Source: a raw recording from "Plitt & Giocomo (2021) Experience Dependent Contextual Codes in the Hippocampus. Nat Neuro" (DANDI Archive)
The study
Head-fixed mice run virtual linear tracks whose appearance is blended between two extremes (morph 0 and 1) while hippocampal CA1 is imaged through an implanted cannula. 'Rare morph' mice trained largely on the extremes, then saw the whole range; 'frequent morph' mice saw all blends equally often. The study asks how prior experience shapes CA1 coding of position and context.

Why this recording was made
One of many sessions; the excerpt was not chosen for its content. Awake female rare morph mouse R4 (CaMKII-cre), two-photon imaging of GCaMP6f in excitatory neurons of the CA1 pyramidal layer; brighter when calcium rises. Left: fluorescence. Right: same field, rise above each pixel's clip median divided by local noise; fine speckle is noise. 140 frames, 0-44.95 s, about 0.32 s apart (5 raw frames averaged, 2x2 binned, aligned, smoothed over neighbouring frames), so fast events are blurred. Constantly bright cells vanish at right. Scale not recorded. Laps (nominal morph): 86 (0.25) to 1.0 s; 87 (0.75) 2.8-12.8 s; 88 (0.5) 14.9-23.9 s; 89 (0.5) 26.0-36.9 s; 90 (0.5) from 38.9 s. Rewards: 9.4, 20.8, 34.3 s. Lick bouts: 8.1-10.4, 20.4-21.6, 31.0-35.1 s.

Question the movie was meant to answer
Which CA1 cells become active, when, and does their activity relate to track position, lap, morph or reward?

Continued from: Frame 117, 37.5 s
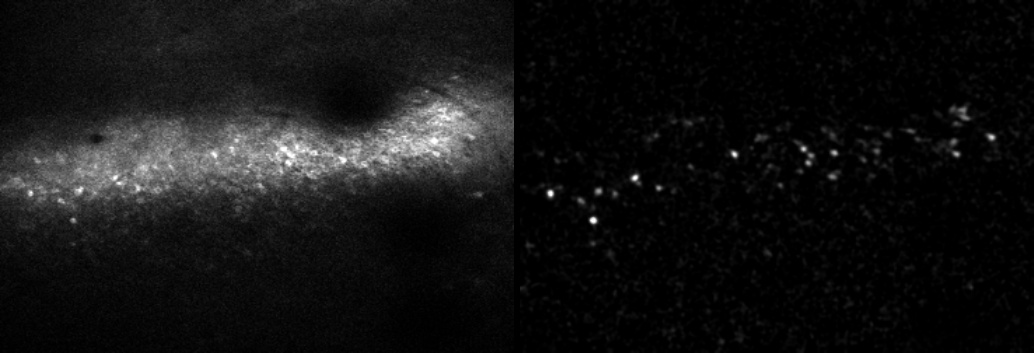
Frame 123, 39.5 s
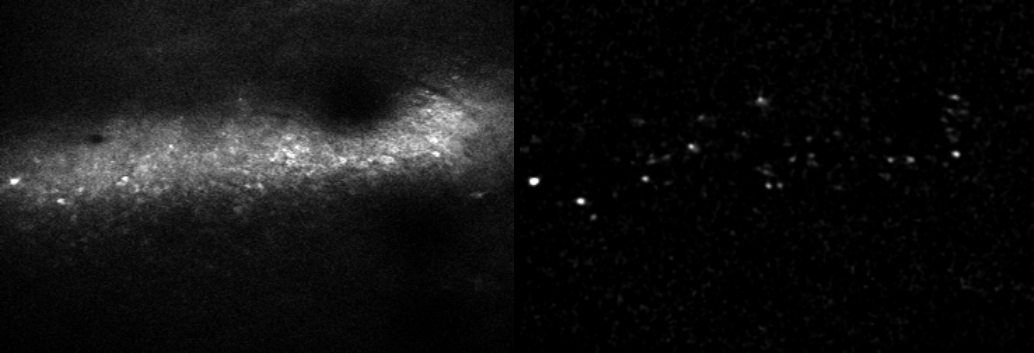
CA1 runs a staggered sequence through the gap, then clears most of it as lap 90 (morph 0.5) begins at 38.9 s. Toward the far end, the deeper cell and one nearer the extreme end stay bright through 38.2 s but lose most of their calcium signal by 38.5-38.8 s, as a cell lying between them rises to a peak around 38.5-39.1 s. Different cells therefore seem to cover different parts of the gap, instead of all firing until the lap starts. Mid-layer cells near the vessel shadow hold to 38.8 s and are nearly gone by 39.5 s, the fourth drop around lap onset, though one cell beyond the shadow outlasts it.

The extreme-end cell emerges at 39.1 s and is strong at 39.5 s, matching its delay in the three earlier laps. This strengthens the case for a stable early-track field. The mouse's mean speed hardly changes across the gap (55-57 cm/s), so resumed running is an unlikely cue.

A cell at the layer's shallow margin also lights up from 39.1 s, with faint radiating processes, probably dendrites. Its site flashed within the first second of laps 87, 88 and 89 too, so it is another early-track cell, separate from the shallow-margin cell seen later in laps 88 and 89.

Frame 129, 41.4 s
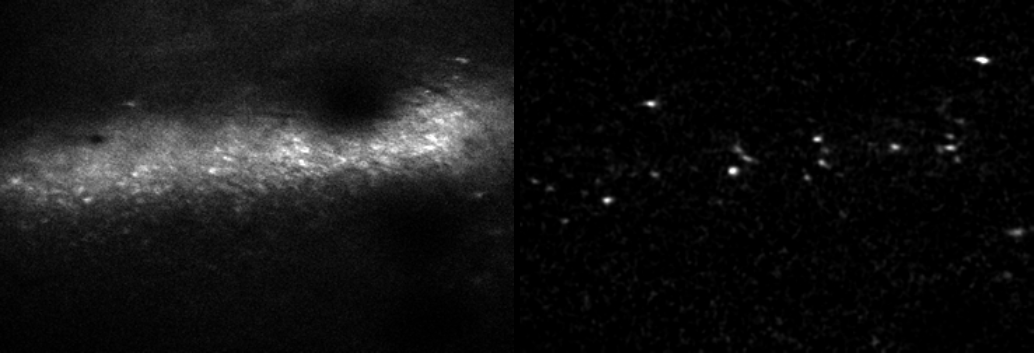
CA1 repeats much of its opening sequence in lap 90 while the mouse runs more slowly than before (mean 37 cm/s over 40-42 s, against 58-65 cm/s at this stage of earlier laps). The extreme-end cell stays strong through 40.4 s and is fading by 41.1 s, lasting about a second longer than in earlier laps. Its usual deeper successor rises only weakly from 40.1 s, about on time and near its usual track position. The stronger deep cell at 41.1-41.4 s is a different neighbour, so this is a change in which cells respond and not simply a delayed handover.

Beyond the vessel shadow, an upper cell is active from 39.8 to 40.4 s. The cell outside the layer and the shallow-margin cell that flared together in lap 89 rise from 40.7 s and are strong at 41.1-41.4 s. The outside-layer cell's delay after onset, about 2.5 s, matches all three earlier laps, while its position comes roughly 15 cm earlier. Elapsed time or running history may therefore shape it as well as place, though positions here are interpolated.

A branched structure at the field's edge lights up by 40.4 s and loses its processes before its soma by 41.4 s. Its soma lies apart from those of the earlier branched structures, so it is probably another cell.

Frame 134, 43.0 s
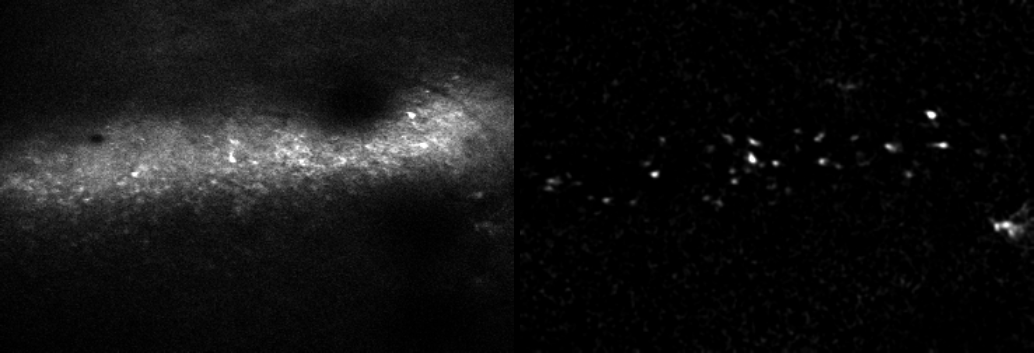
CA1 leaves the sequence it followed in earlier laps about 3.5-4 s into lap 90. The cell outside the layer beyond the vessel shadow is strong to 41.7 s and gone by 42.7 s, and the shallow-margin cell fades alongside it by 42.4 s, much as the same two cells did in laps 88 and 89. After that the match fails. At the same track positions, population activity still resembles lap 89's at 41.7 s (correlation 0.66) but no earlier lap's at 43.0 s (0.05-0.18). The sustained far-end cell of laps 87-89 does not appear. The layer's fixed structure is unchanged, so lost focus is unlikely. This resembles remapping within a lap: morph 0.5 is ambiguous, and in other work hippocampal activity can jump between two stored maps after an abrupt change of cues (PMC5575492). The slower run just before could contribute.

Handovers continue within the new set. Toward the far end, a deep cell fades as a neighbour strengthens from 42.0 s. Beyond the shadow, one cell peaks at 42.0-42.4 s and weakens as a shallower one brightens by 42.7 s.

A branched structure lights up faintly at 42.4 s and with several bright parts by 43.0 s. It sits beside the one active at 40.4 s, at the site of the faint flare in lap 88, so two neighbouring cells probably account for the two events.

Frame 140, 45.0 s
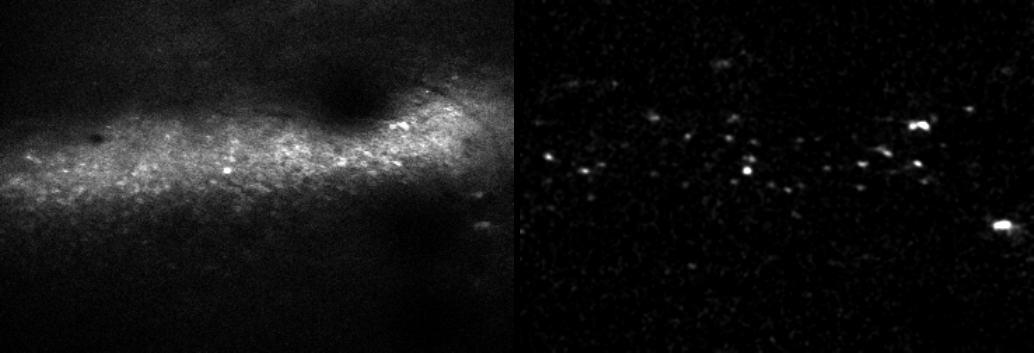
CA1 continues lap 90 with an ensemble unlike that of the earlier laps, handing over locally 4-6 s after onset with no licking or reward yet to drive it. Of ten sites active at about 200-300 cm in all three previous laps, nine stay near baseline, while several bright cells were weak or silent before. Beyond the vessel shadow, the bright upper cell dims by 44.0 s as an adjacent pair just deeper lights up, one member at 44.3 s and the other by 44.6 s. A second cell there fades as a deeper neighbour rises. In mid-layer, one cell holds calcium to 44.0 s before the cell just below it takes over, while an extreme-end cell emerges by 44.3 s. Running has recovered to a mean of 54 cm/s, so slowness alone does not explain the change; a switch of map at this ambiguous morph is the stronger reading, though one lap cannot prove it.

The broad haze is not evident by 6.0 s, although the mouse has reached about 300 cm, where it began in earlier laps. The mouse has not yet slowed and the layer has not shifted, which fits movement during braking.

The branched structure's processes dim first, by 44.6 s, while its soma stays bright. This fits fast dendritic clearance, so a neuron remains likelier than tissue motion.

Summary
CA1 pyramidal cells divide the mouse's journey among small, changing sets of neurons. Each cell raises calcium for roughly half a second to a few seconds, probably while it fires, and then others take over. Most of the layer stays near baseline at any moment.

Laps 87, 88 and much of 89 replay one sequence. An extreme-end cell and then a deeper successor open each lap (2.8, 14.9, 26.0 s), further sets follow mid-track, and approach sets arise before licking or reward. Broader, staggered sets fill the gaps and largely clear as each lap begins.

The sequence also breaks. Lap 89 uses a different set around 33-36 s, while the mouse creeps toward reward, then returns to the familiar one. Lap 90 opens like the others but from about 42.5 s activates a mostly different ensemble. CA3 and entorhinal input probably select the cells.

The haze beside the shadow accompanied a slight shift of the layer as the mouse slowed in laps 87-89, so it is probably largely tissue movement.

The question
Largely answered for position, partly for the rest. At matching track positions, population activity correlates 0.60-0.69 between laps 87, 88 and 89, and about -0.07 at positions well apart. Aligning by time since lap onset does slightly worse (0.48-0.58), so position is favoured, though the two are nearly matched.

Reward starts little of the activity: many changes precede delivery, and the deep cell near the shadow rose before reward in laps 87 and 89 and was weak in lap 88. Some activity belongs to the gap.

Morph probably matters, but not in proportion to its value. Laps at 0.75 and 0.5 shared a sequence, whereas lap 86 (0.25), seen for only its last second, shared almost none of it at the same positions. Lap 90 (0.5) left the sequence midway. In another session of this mouse, laps at morph 0 and 1 were uncorrelated, while laps at 1 and 0.5 shared activity, up to 0.7 early on the track. A switch between stored maps would fit, but needs many more laps.

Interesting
1. Lap 90 changes ensemble in mid-lap (about 42.5 s): nine of ten sites active at 200-300 cm in all three earlier laps stay near baseline, while the focal plane is unchanged. I am confident of the change, less of its cause; slower running preceded it. Comparing these cells with laps at morph 0 and 1 would show whether the mouse switched maps.

2. The gap has its own sequence, largely repeated in the last three gaps. After lap 86 only its later part resembles the others, so early gap activity may carry the finished lap and later activity the next start. In related work some CA1 fields are set relative to reward and extend sparsely into the gap (PMC12229899). Varying gap length while tracking speed would separate time, running and anticipation.

3. Several branched structures outside the layer light up at different times (10-11, 18, 23, 25, 41, 43-45 s), probably at least four cells. In the three clearest, processes fade before the soma, also in the unprocessed fluorescence; thin dendrites may clear calcium faster. Cell type is less certain. Later staining for neuronal and glial markers would test it.

4. Near the shadow, the same cells recur late in laps 87-89, but their order is not a clean deep-to-shallow sweep; "deep" here means only farther from the shadowed edge. Work in freely moving mice found no topography of CA1 place fields (PMC12933062).

